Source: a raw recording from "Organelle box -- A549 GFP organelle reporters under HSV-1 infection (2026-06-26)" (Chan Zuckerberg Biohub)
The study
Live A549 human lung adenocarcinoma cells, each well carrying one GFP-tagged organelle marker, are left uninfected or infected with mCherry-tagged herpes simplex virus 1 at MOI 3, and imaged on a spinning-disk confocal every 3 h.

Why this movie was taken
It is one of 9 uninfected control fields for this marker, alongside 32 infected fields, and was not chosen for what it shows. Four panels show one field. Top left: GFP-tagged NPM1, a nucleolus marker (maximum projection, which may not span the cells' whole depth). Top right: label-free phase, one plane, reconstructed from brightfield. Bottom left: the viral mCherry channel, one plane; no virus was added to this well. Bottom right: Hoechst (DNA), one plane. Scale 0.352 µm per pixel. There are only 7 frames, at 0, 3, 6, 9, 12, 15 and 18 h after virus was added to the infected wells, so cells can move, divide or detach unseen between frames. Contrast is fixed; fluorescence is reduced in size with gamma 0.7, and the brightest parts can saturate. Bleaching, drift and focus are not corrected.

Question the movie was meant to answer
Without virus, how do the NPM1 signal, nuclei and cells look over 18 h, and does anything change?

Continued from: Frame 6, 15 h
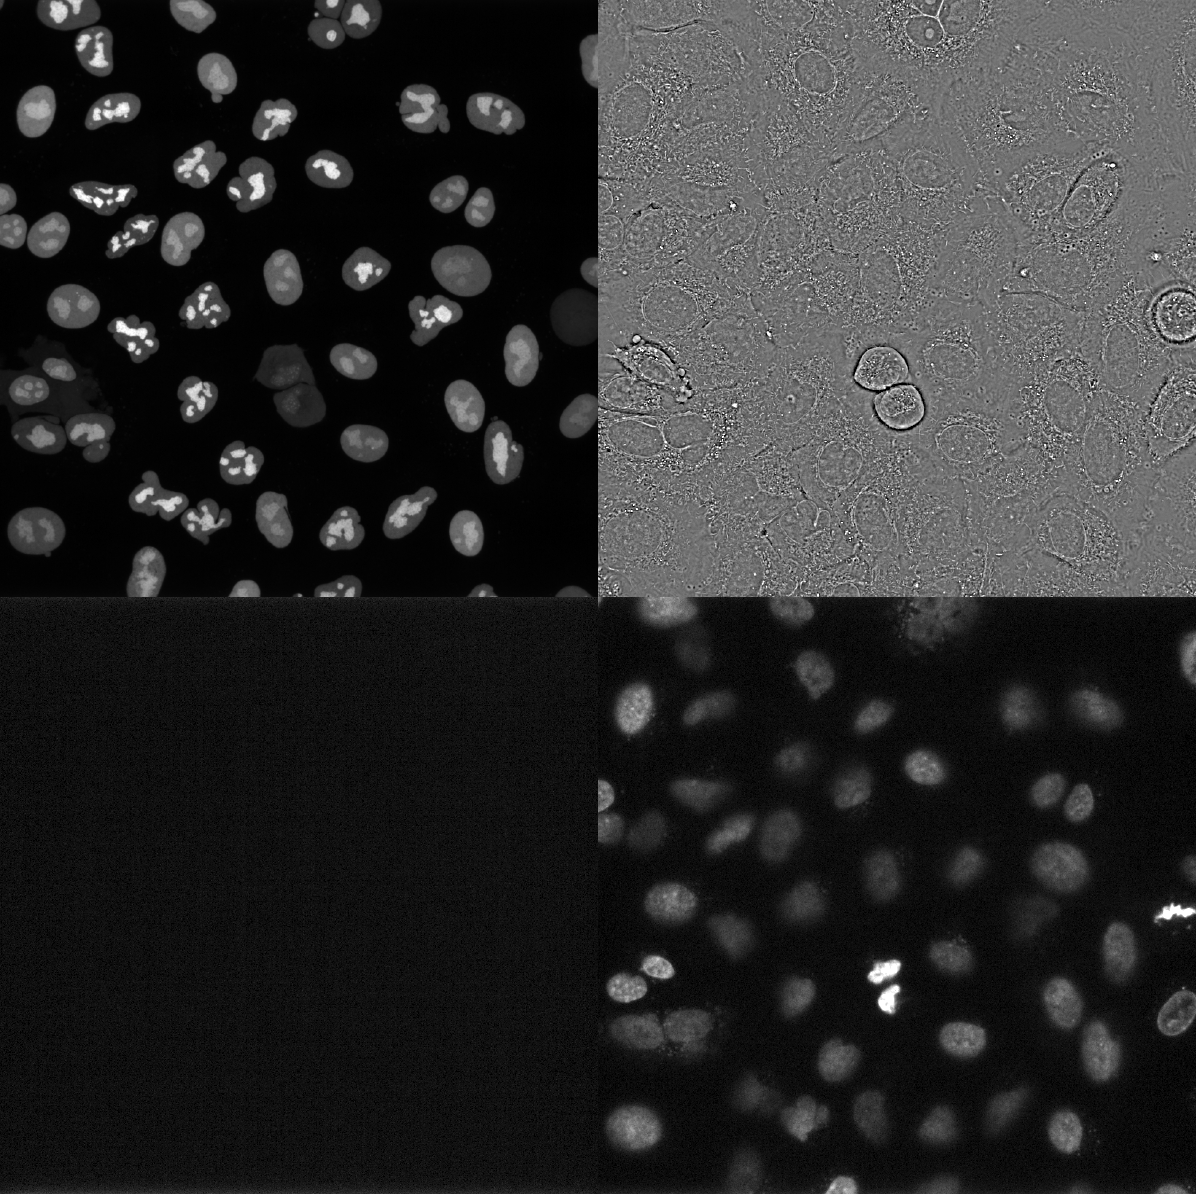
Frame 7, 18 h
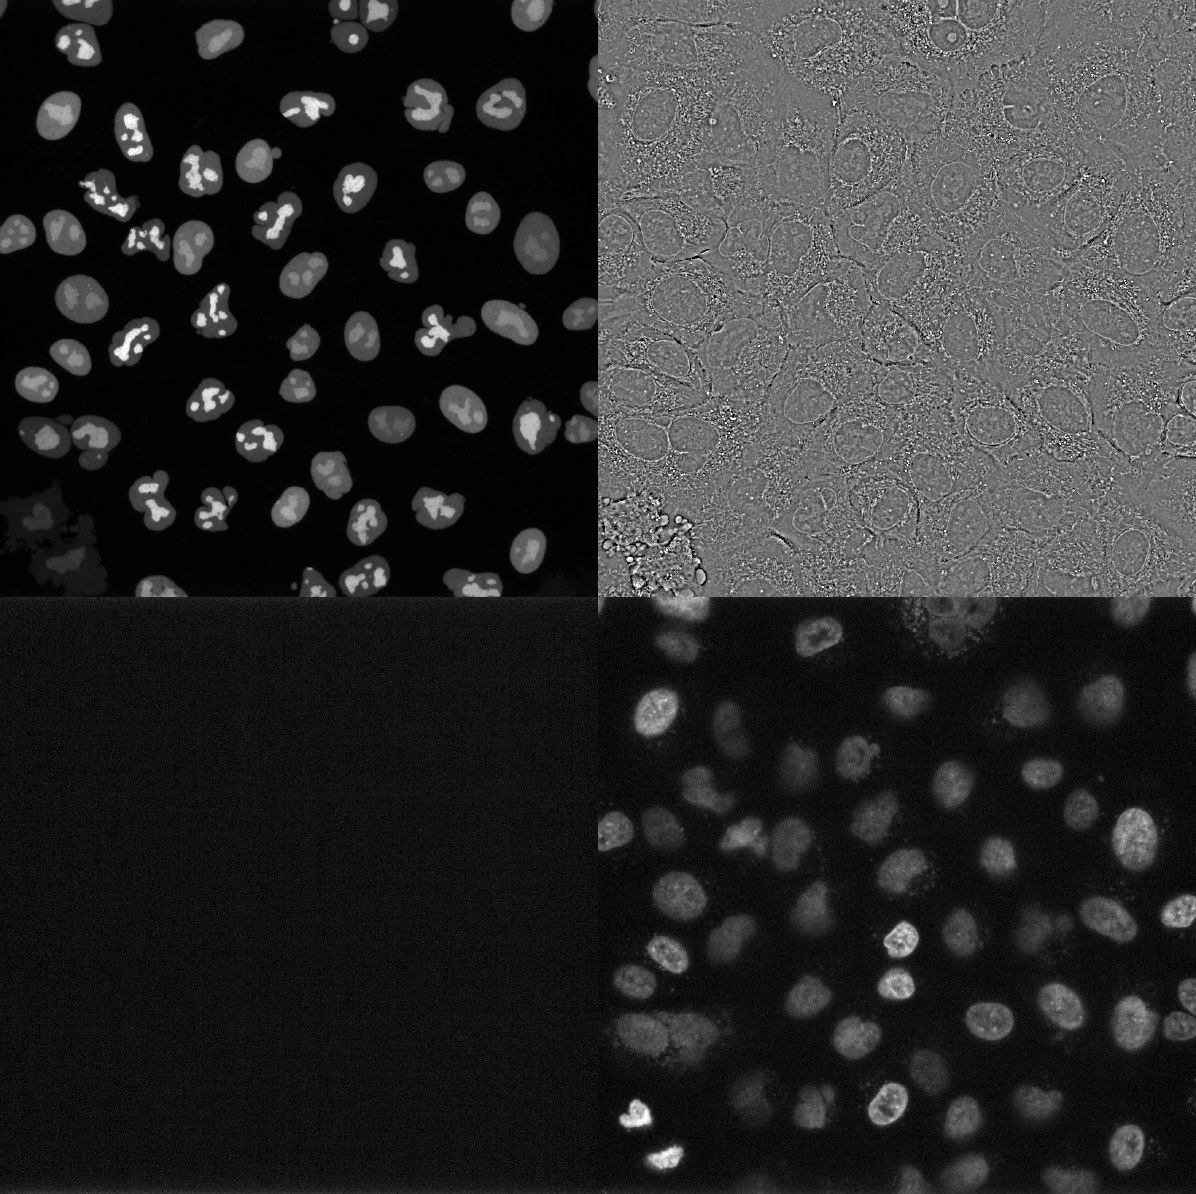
The telophase pair has rebuilt its nucleoli within 3 h. Its two small nuclei still have compact, bright Hoechst, but each now holds discrete NPM1 nucleoli and the cytoplasmic pool is gone. The further-advanced pair near the left edge has also cleared its cytoplasmic NPM1 and stopped blebbing, again fitting recovered nuclear import. The rounded metaphase cell is gone; a nucleus near its site may be a daughter, with the other unseen.

Below that cleared pair, a large interphase nucleus has given way to two compact Hoechst masses. NPM1 is spread faintly through the blebbing cells and is about twice as bright over the DNA, a share near half, so re-import may have begun. Late division is the likelier reading, because its neighbours blebbed with cytoplasmic NPM1 at 15 h and have since recovered; death during or after mitosis remains possible because the blebs are extensive and the outcome is unseen.

Other nuclei mostly keep recognisable nucleoli, some remain lobed or budded, and viral signal is still absent. Over 18 h, uninfected cells crowded the field, and their strongest NPM1 changes followed division, usually reversibly.

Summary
A549 nucleoli are condensates whose NPM1-rich outer region supports ribosome assembly. In this layer they kept recognisable patterns through interphase; one nucleus held about five separate nucleoli from 0 to 9 h, then divided by 12 h. Mitosis was the main visible reset. NPM1 spread dimly through a cell with a metaphase plate at 6 h and cells with uneven chromosomes at 9 and 12 h. Daughters at 9 h carried fine NPM1 foci over their DNA plus a cytoplasmic pool, fitting prenucleolar bodies. A telophase pair at 15 h had separate nucleoli and no visible cytoplasmic NPM1 by 18 h, so rebuilding took under 3 h; some divisions passed entirely between frames. Another pair at 15 h had nucleoli while cytoplasmic NPM1 lingered, suggesting that nucleoli form before import finishes clearing the pool. From other work, falling CDK1 activity and phosphatases let rRNA synthesis resume (PMC4449194); the movie does not measure them. Cells closed the open bay, from about a quarter of the field at 0 h to none by 15 h, while division and probably immigration raised the count from roughly 32 to 59 nuclear outlines.

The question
Without virus, NPM1 stays mainly nuclear and nucleolar in most cells, its brightness varies severalfold between cells, and no viral signal appears at any time. What changes is cell density, division and nuclear shape. Nuclei with bright NPM1 were lobed in about 37% of outlines at 0 to 9 h and 65% at 12 to 18 h; dimmer nuclei barely changed (18% and 21%). Nucleolar NPM1 also dimmed by about a tenth to a half in nuclei followed between divisions, which could be bleaching or dilution by growth. Diffuse or cytoplasmic NPM1 needs checking against mitosis and its exit (6 to 18 h) before being blamed on HSV-1. In one infected field of this experiment NPM1 instead became diffuse within persisting nuclei whose Hoechst was pushed to the rim, so condensed chromosomes or paired daughters help separate the two. The movie answers clearly for general appearance but only partly for rates: it is one field with 3 h gaps, possible saturation, varying Hoechst focus and uncertain cell identities, and the lobing counts include the same nuclei repeatedly.

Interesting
The lobing seems to arise at division. Three bright, smooth oval nuclei that divided between 9 and 15 h left irregular or lobed daughters, whereas three dimmer ones left smooth daughters. Other work finds that nuclear blebs typically form within 12 h of mitotic exit (PMC13761373), and that oxidative stress in mitosis disturbs envelope reassembly and nuclear shape (PMC6548778), so tag expression or light damage acting at mitosis is possible. Among three other control fields of this well, the rise was clear in one, modest in one and absent in one. The trend here is moderately certain; its cause is unknown. Comparing divisions at matched NPM1 level in untagged cells and under reduced light, with lamin and γH2AX staining, would separate these.

Closely packed nuclei at the upper edge and left edge persist for hours, with Hoechst specks around them already at 6 h and no clear increase by 18 h; specks also occur beside ordinary nuclei. The packed nuclei may belong to multinucleate cells; the specks could be mitochondrial DNA, lysosomal dye, DNA fragments or mycoplasma. Confidence is moderate for multinucleation, low for the specks. Membrane, mitochondrial and lysosomal stains, plus a mycoplasma test, would help.

The blebbing pair at 18 h has two chromatin masses and extensive blebs. Late division is favoured, because neighbours that blebbed at 15 h recovered by 18 h, but mitotic death is not excluded. Imaging every 5 minutes with a caspase reporter would decide.

